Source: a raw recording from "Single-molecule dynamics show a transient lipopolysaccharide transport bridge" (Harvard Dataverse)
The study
The authors film single dye-labelled subunits (LptA, B, C, D or E) of the machine that carries LPS from the inner to the outer membrane of bacteria, inferred to be live Escherichia coli. They compare subunits and conditions, with controls.

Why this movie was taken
It is one of many tracking recordings of labelled LptA, the periplasmic subunit, in cells carrying arabinose-inducible LptC(G153R), a mutant with disrupted binding to LptA. Here arabinose was added, according to the file name; uninduced cells are the control. Grey is labelled LptA; the file name suggests a JF dye, exact dye and tag unknown. TIRF lights only the cell side next to the coverslip. Cell outlines are not shown. Frames are 0.10 s apart for 15.2 s, the first 150 of 500, with no stimulus during filming. The view is a spot-rich 30.7 µm crop at 0.080 µm per pixel, smoothed, background-subtracted and at fixed contrast, so the brightest objects saturate; there is no drift or bleach correction. Spots may vanish by bleaching, blinking or leaving the lit zone, and some may be dye on the glass. Brightness and spot counts cannot be compared between movies.

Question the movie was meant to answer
How do labelled LptA molecules move, or stay in place, when LptC(G153R) is induced?

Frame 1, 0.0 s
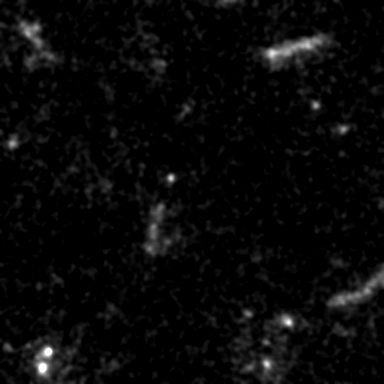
LptA is the periplasmic link in the machine that carries LPS to the cell surface. In work on *E. coli*, the ATPase LptB2 powers LptF and LptG to extract LPS from the inner membrane and pass it to LptC; LptA then bridges the periplasm to LptD and LptE, which insert LPS into the outer membrane. An LptA molecule held in a bridge should stay nearly still, whereas an unbound one should diffuse fast enough to blur within an exposure of about 0.1 s. Induced LptC(G153R), which binds LptA poorly, probably competes with normal LptC for places in the machine, so the test is whether LptA loses its stable anchorage.

At the start, labelled LptA appears both as compact spots, some isolated and some clustered within faint haze, and as extended signal. Two bands, one about 5–6 µm long and the other cut off by the field edge, have the elongated form expected of rod-shaped cells; they could hold many unresolved or mobile LptA molecules, though nonspecific dye or autofluorescence is possible. The compact spots are candidates for confined LptA, but isolated ones may be dye on the glass, and the saturated pair may contain several molecules. One frame cannot establish binding or mobility; persistence and displacement must.

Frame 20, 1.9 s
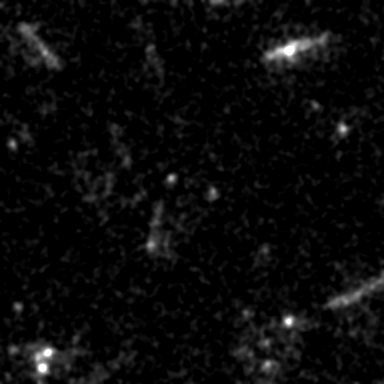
Two kinds of LptA behaviour now separate. Some labelled molecules are held: the saturated pair and several isolated spots keep their positions to within about 0.1–0.2 µm over 1.9 s, whereas a freely diffusing periplasmic protein would probably travel micrometres. That fits LptA anchored in a bridge or on LptD, but dye stuck to glass would look the same, so stillness alone does not show that bridges survive LptC(G153R).

The rod-shaped bands keep their outlines while their internal texture reshuffles between frames, as expected if unresolved LptA moves within a stationary cell, though noise contributes. In the longer band, a compact bright spot stands out near mid-length at 1.9 s. LptA may have been captured there or a dye may have switched on; persistence will decide.

The bright spot beside the lower hazy cluster is elongated through 0.6 s and rounder from 1.0 s, perhaps because one of two close emitters moved or went dark.

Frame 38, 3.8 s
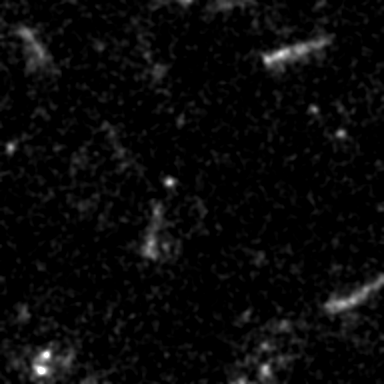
Several held LptA signals end here, but their loss does not by itself mean LptA let go. In the longer band, the compact spot stays at one site from about 1.8 to 2.7 s and then disappears while the band persists. Lasting nearly 1 s, it fits transient anchorage of LptA, perhaps several molecules given its brightness, ending by release or bleaching. The bright spot beside the lower hazy cluster loses most of its signal in a single 0.1 s step at 2.3 s, leaving a dimmer spot at the same place. Such a step is what one dye, or one small group, going dark would give, with another label still held there. A spot about 3.5 µm from the steady mid-field molecule is briefer, visible only from 1.8 to 2.2 s.

One isolated emitter argues for caution: it dims to about half for one frame at 2.2 s and recovers at the same site, so held LptA can fluctuate without leaving.

The remaining spots shift together by about 0.35 µm, as do the bands, so this is drift rather than LptA diffusion; relative to one another they barely move. LptA within the bands still looks unresolved and probably mobile, so both populations coexist with induced LptC(G153R).

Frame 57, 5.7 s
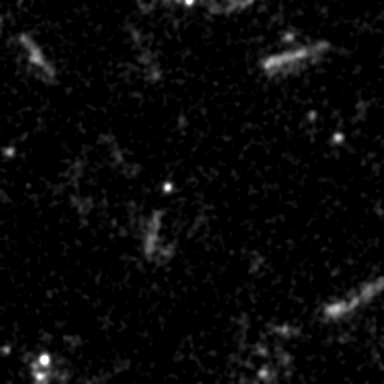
LptA now shows slow, restricted movement as well as long-lived holding. About 3.5 µm from the steady mid-field molecule, a spot is visible from 4.0 to 4.5 s at the place where one showed near 2 s. It wanders over about 0.5 µm, with steps up to about 0.3 µm per frame, whereas held spots typically jitter by under 0.1 µm. A fainter spot returns there at 5.2–5.4 s. This could be one blinking LptA exploring a small area or separate visitors, probably in a dim cell.

A second emitter does something similar: appearing at 4.8 s beside the held spot beyond the longer band, it moves about 0.6 µm toward that spot by 5.1 s, and signal shows closer still at 5.5–5.7 s. These displacements are short for a freely diffusing periplasmic protein, so LptA may be moving with a membrane partner or binding intermittently. A third, saturating spot lights in the lower hazy cluster at 4.3–5.5 s, but it sits too near the field edge for its loss to be read.

The longest-lived emitters shift about 0.4 µm together with the bands, so they remain immobile relative to the cells. Signal within the bands fluctuates without any lasting gathering. None of this yet separates residual bridges from LptA held elsewhere despite LptC(G153R).

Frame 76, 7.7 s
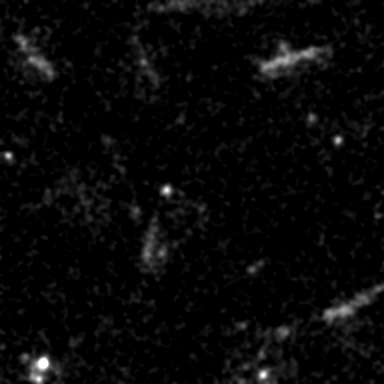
LptA signal recurs at the same places, through either repeated visits or blinking of one molecule. The site about 3.5 µm from the steady mid-field molecule, already active at 4.0–4.5 s, lights at 5.8–6.1 s, is missing at 6.3 s, flickers weakly near 6.5 s and returns brightly at 7.0–7.3 s. Its position varies by a few tenths of a micrometre, more than the held spots do, so LptA here seems confined to a small area rather than fixed to a point. Another spot, just outside the longer band, is bright from 5.8 to 6.9 s, is lost by 7.3 s and leaves a faint, brief return at 7.5–7.7 s. It lies over 1 µm from the band's axis, so probably on a neighbouring cell or the glass. A spot below the short upper band shows only at 7.0–7.3 s.

The emitter at the upper edge is lost by 7.0 s; drift carries the field the other way, so it bleached, blinked or let go.

In the edge-cut band, LptA signal stays strongest toward the visible end and otherwise only fluctuates from frame to frame, with no sign of a lasting capture. Several long-lived emitters shift only with the drift, about 0.2–0.3 µm. Both populations therefore persist with LptC(G153R) induced.

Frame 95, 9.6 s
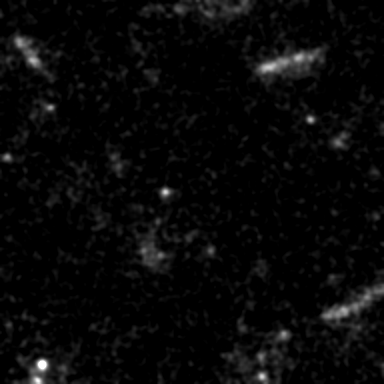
LptA is again caught at a fixed site, this time for longer than the brief visits before. A spot absent through 7.9 s reaches full brightness in a single frame at 8.0 s, about 6 µm from the steady mid-field molecule, and stays in place to the end of this interval. Its brightness varies about twofold either side of its usual level, peaking at 8.8 s and dipping at 9.3 and 9.6 s, but it never goes dark. Lasting at least 1.6 s, with frame-to-frame jitter below 0.1 µm like the other held spots, it fits LptA captured at an anchor, or an already held dye switching on; the abrupt start cannot tell these apart. Dye fluctuation or small height changes in the evanescent field could explain the variation.

A held emitter beyond the longer band is elongated at times between 8.1 and 9.4 s and becomes diffuse at 9.6 s, probably because a second molecule lies about 0.5 µm away. The spot below the short upper band lights again within the last few frames, where it flashed at 7.0–7.3 s.

Band signal keeps fluctuating, and the mid-field molecule moves only with drift, under 0.2 µm. LptA holding therefore remains visible with LptC(G153R) induced, but its binding partner is unresolved.

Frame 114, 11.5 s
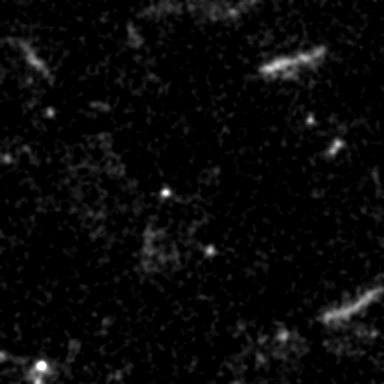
LptA molecules can now be followed as they move along dim cells. In a faint rod about 4 µm from the saturated pair, one spot travels about 1.6 µm between 9.8 and 10.6 s, keeping to a line and stepping about 0.3 µm per frame, several times the jitter of held spots. In another faint rod, a spot about 4 µm from the steady mid-field molecule at 10.3 s is carried about 1.4 µm along the rod by 11.3 s, dimming twice on the way; this is probably one molecule, though two visitors are possible. Effective diffusion of a few tenths of a µm²/s would fit the first run. That is slower than expected for a free periplasmic protein, so LptA may be riding on a mobile membrane partner or binding intermittently; faster molecules would blur and be missed.

Meanwhile the site about 6 µm from the mid-field molecule stays lit in place throughout, varying in brightness. The emitter beyond the longer band is compact again from 9.9 s and two-lobed at 11.5 s, as expected if a second molecule comes and goes beside it. The bright spot in the lower hazy cluster is lost at about 10.7 s through bleaching or release.

Faint rod-shaped streaks keep the places and brightness they had before, probably unresolved LptA in dim cells. With drift of about 0.1 µm, held and mobile LptA coexist under LptC(G153R) induction.

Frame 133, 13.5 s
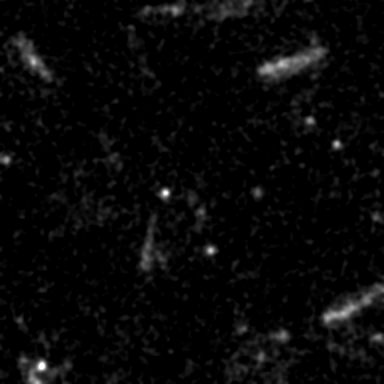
LptA remains held at several sites, while unresolved LptA persists in rod-shaped bands that probably mark dim cells. In the hazy patch below the steady mid-field molecule, a narrow streak about 4 µm long keeps its place through this interval as it did before. Its sharpness varies from frame to frame, but its persistence points to many LptA molecules spread along one cell rather than a single molecule's run; a fainter rod on the other side is equally steady. In the longer band, LptA signal is stronger in one half from about 11.5 to 13.3 s, then evens out by 13.5 s, so this gathering lasted under 2 s. Transient crowding or capture of several molecules could cause it.

The site about 6 µm away dims to about half between 11.8 and 12.7 s and is bright again by 13.0 s without leaving its place, as expected from dye fluctuation or small height changes. The two-lobed emitter is compact from 12.0 s, favouring a second molecule that went dark or left. The spot near the short upper band is lost after 11.9 s. The site about 3.5 µm from the mid-field molecule lights again from 13.2 s, and one spot elsewhere, at 13.5 s, is too brief to classify. With LptC(G153R) induced, both behaviours still coexist.

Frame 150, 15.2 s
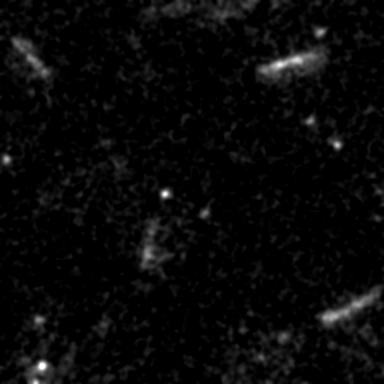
LptA at two sites flickers and vanishes on different schedules, which points to independent molecules rather than shared surroundings. The site about 6 µm from the steady mid-field molecule is bright to 14.0 s, dims modestly at 14.1–14.2 s, recovers at 14.3 s and goes dark by 14.5 s after about 6.5 s in one place. The site about 3.5 µm from the mid-field molecule disappears fully at 14.1–14.2 s, flashes at 14.3 s, disappears again, and returns at full brightness at 14.6–14.8 s when its neighbour is already dark. It also shifts by about 0.5 µm, so its LptA is confined but not fixed. The final loss at the farther site cannot distinguish release from bleaching.

LptA in the hazy patch persists in place, changing between streak and irregular patch, as expected for several mobile molecules confined in a dim cell. In the edge-cut band, signal is briefly stronger at the visible end at 13.8–14.3 s and back to its usual level by 14.8 s; elsewhere the band signal only fluctuates. A new spot lights beside the longer band from 14.7 s, too late to classify. Held and mobile LptA still coexist with LptC(G153R) induced, but without the uninduced control, the mutant's effect stays unresolved.

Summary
In work on *E. coli*, LptB2FG extracts LPS from the inner membrane and passes it through LptC to LptA, which bridges to LptD/E in the outer membrane. Here labelled LptA behaved in three main ways while LptC(G153R) was induced. Some molecules stayed held: the mid-field spot, the pair of spots near the longer band and part of the saturated cluster lasted from 0.0 to 15.2 s. The isolated ones moved about 1.3 µm with the bands, mostly before 7.7 s, but scattered only 0.03–0.04 µm once this drift was removed. Others moved slowly: single spots travelled about 1.4–1.6 µm along dim rods (9.8–10.6 and 10.3–11.3 s), and one site was visited repeatedly over an area of about 0.5 µm. Meanwhile, unresolved signal kept fluctuating inside stationary rod-shaped bands, probably LptA diffusing within cells; a gathering at 11.5–13.3 s dispersed. Captures could be brief (1.8–2.7 s) or longer (8.0–14.4 s). Blinking, bleaching and release could not be separated. The system showed no clear progressive change.

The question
The movie answers partly. With LptC(G153R) induced, LptA shows both prolonged stillness and mobility. Stillness is clearest in the mid-field spot, which keeps its place relative to other spots throughout. Mobility is clearest in the spot that steps about 0.3 µm per frame along a dim rod at 9.8–10.6 s, against under 0.1 µm for held spots; faster molecules would blur. Stationary spots could be residual bridges through normal LptC, if present, LptA held by LptD or dye on glass. In two companion recordings with cell outlines, one induced and one probably uninduced, most held spots lie on cells, which makes dye on glass a less likely explanation for most of them. An uninduced recording also contains still and mobile spots, so their coexistence alone is not an effect of the mutant. In other work, LptA is degraded when its docking sites are missing (PMC8727689), so unanchored LptA may be underrepresented. Without matched tracking of both conditions, the movie cannot show whether the mutant shortens binding or reduces the held fraction.

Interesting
1. LptA signal differs greatly between likely cells: two bands stay bright while other rods stay faint. Cells may differ in LptA amount, labelling or contact with the coverslip. I am moderately sure of the difference, not its cause. Cell outlines, a second uniform label and a reporter of LptC(G153R) level would test it.

2. The longer band has a bright ridge with fainter haze along the same flank throughout the movie. LptA might be enriched along one side, but a tilted or neighbouring cell is equally plausible. I am confident of the asymmetry but not of its cause. Membrane staining and three-dimensional imaging would decide.

3. Some LptA moves at an intermediate speed, effectively a few tenths of a µm²/s in the clearest run: faster than held spots, yet slower than expected for a free periplasmic protein. It may ride on a mobile inner-membrane complex or bind intermittently. Confidence is moderate for the movement and low for its cause, because few tracks are visible. Tracking LptC and LptA together at shorter exposure, with and without the mutant, would test it.

